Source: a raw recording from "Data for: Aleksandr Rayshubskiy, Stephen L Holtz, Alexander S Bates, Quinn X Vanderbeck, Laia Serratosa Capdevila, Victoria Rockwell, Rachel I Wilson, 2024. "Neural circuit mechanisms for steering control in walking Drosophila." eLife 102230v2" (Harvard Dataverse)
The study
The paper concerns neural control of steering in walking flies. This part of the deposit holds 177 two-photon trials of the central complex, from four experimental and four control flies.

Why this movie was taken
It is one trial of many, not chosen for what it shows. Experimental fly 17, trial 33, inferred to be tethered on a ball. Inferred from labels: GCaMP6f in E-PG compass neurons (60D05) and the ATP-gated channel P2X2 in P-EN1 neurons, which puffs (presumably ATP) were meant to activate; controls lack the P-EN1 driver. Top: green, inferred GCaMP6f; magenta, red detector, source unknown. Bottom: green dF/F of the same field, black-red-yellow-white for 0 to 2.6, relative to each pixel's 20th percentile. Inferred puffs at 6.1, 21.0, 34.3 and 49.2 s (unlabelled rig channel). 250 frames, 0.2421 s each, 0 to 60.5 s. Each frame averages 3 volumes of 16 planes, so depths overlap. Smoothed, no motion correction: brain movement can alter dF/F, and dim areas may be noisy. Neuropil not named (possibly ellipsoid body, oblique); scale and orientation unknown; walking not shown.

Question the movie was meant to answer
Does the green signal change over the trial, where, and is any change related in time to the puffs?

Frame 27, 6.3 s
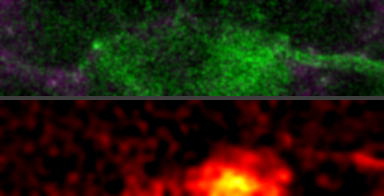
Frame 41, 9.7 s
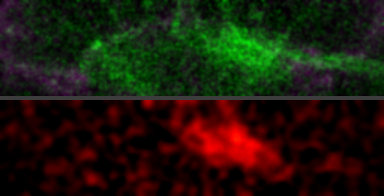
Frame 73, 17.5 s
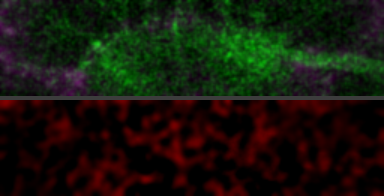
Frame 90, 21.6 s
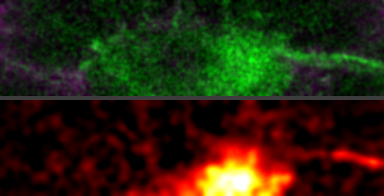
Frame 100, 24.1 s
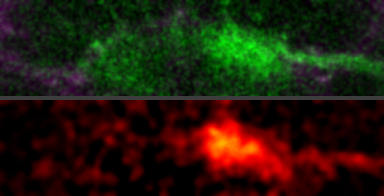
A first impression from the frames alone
Activity reaches the same outer-margin band about 2.5 to 3.6 s after each of the first three puffs, even when a lull interrupts the path. Seen: after puff 1 (6.1 s) the deep response has moved to the interior and flank by 8.5 s and to an outer band by 9.7 s. After puff 2 (21.0 s) the band is present at 24.1 s. After puff 3 (34.3 s) the deep response fades to a faint rise by 36.7 to 37.4 s, yet a strong band appears in the same place at 37.9 s. The third arrival resembles the earlier ones in place and delay although no continuous travel is visible. Inference: ATP may offset the compass from its preferred sector, and a stereotyped return (offset P-EN1 projections or a corrective turn) may bring it back, with bump amplitude separable from bump position. Against this, outer bouts also occur without puffs, and puff 4 has no band at that delay (silent at 52.0 to 52.2 s, band at 54.2 s).

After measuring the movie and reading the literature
Fly compass activity shifts after a puff
A chemical puff lit the same spot of the fly's internal compass 4 of 4 times, and after 3 of the 4 puffs activity was next seen where it usually sat in this recording, but neither the timing nor the return was more regular than chance would give.

What cannot be tested comes first: walking is not shown, so whether any shift follows a turn is untested, and only four puffs and four flies' worth of experimental movies were available. The tests that could be run mostly went against a special return.

Each of four puffs lights the same deep sector of the compass within about a second, with nearly identical maps (4 of 4, median r 0.96), also in the raw green signal. A dim control fly shows no reproducible counterpart. After 3 of 4 puffs the outer-margin band is active 2.4 to 3.8 s later, and those three maps resemble one another. After the fourth that window is silent.

The stereotyped part of the claim does not hold. By one threshold, arrivals fall at 2.4, 2.0, 3.2 and 4.6 s, and the excess over random times is p 0.05, or 0.23 against the shifted puff pattern. The band is simply where activity usually sits: 55% of random windows contain it. In three other flies, maps at this delay are no more alike than at random times. Return to the pre-puff pattern occurs after 2 of 5 puffs in fly 23, 5 of 6 in fly 19 and 0 of 2 departures in fly 22, against about 4.3, 5.3 and 0.5 expected from other moments of the same trials. In this movie the band was silent before puffs 1 and 2, so those are not returns to the place just left.

How activity gets to the band is also open. The centre shifts gradually, and the lull after puff 3 is dim rather than silent, but a fading deep spot plus a growing outer one gives nearly the same shift in all three cases. Intermediate maps favour rotation after puffs 1 and 2 and mostly disfavour it after puff 3. Averaging over depths and over a quarter second, with the lower ring out of view, could blur the difference.

The source paper (PMC12279373) reports the general phenomenon: P-EN1 stimulation makes the bump jump, usually to the same place, and compensatory turns return it in 40% of trials with variable delay. It selected stable, non-fading trials. The best explanation is this published jump followed by ordinary, variable bump movement; goal-directed return is possible but not shown here. Amplitude varying with turning is known (PMC5440168). What is left as new, arrival after near-fading, is one event.

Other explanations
1) Coincidence: the evoked response ends and the bump reappears in its habitual sector at no special time. FOR: 16 band runs in 60 s, 55% of random windows positive, return rate at or below chance. AGAINST: after puffs 1 and 2 activity passes straight from the evoked response into the band, with intermediate maps. 0.22; most plausible for puff 3. 2) Stereotyped circuit rebound by P-EN1 offset projections. FOR: 3 similar late maps. AGAINST: puff 4 fails; no common late map in 3 other flies. 0.06. 3) No rotation: deep response decays while outer activity, co-active from the start, outlasts or regrows. FOR: crossfade reproduces the slopes in 3 of 3 and fits puff 3 at least as well in most frames. AGAINST: poorer fit mid-way in puffs 1 and 2. 0.06. 4) Motion or display: raw green agrees, sub-pixel shifts. <0.01.

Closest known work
PMC12279373 (source; opened): same experiment, jump and return reported; it differs in selecting stable, non-fading trials and aligning to walking. Left as new after it: only arrival in the band after near-fading (1 event) and in 2 puffs with no bump there just before. PMC5440168 (opened by passages): E-PG bump amplitude but not width varies with angular velocity, so amplitude is already known to vary separately from shape; no ATP puffs. PMC10881397 (opened by passages): flies turn back to a goal after virtual-environment jumps; images PFL2/PFL3, not EPG neurons. Green et al. 2019: not found by search, not opened, known only as cited in the source. PMC10881393: seen in search, not opened.

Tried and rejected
TESTS THE CLAIM NEEDS. Alignment to yaw: cannot be run (no walking data). All experimental trials: cannot be run (4 puff movies with P-EN1 P2X2 only). Puff locking in this trial: run, not significant. Cross-fly late-map similarity: run, against; it does detect a fixed pattern, the evoked map. Return against within-trial chance: run, against. Rotation against crossfade: run, undecided, slopes identical within 0.3 deg/s. My earlier wording that similar slopes and returns in other flies support a return is withdrawn. 
COULD PROCESSING PRODUCE IT? The evoked response and the bands are in raw green too, so dF/F is not their cause. But each frame averages 3 volumes (0.24 s) and 16 overlapping depths, the ring's lower part is out of the field and dF/F clips at 2.6: these could hide fast rotation, make rotation resemble a crossfade, or hide a bump present before puffs 1 and 2. Azimuths are apparent, not compass angles. Motion, duplicates and saturation rejected.

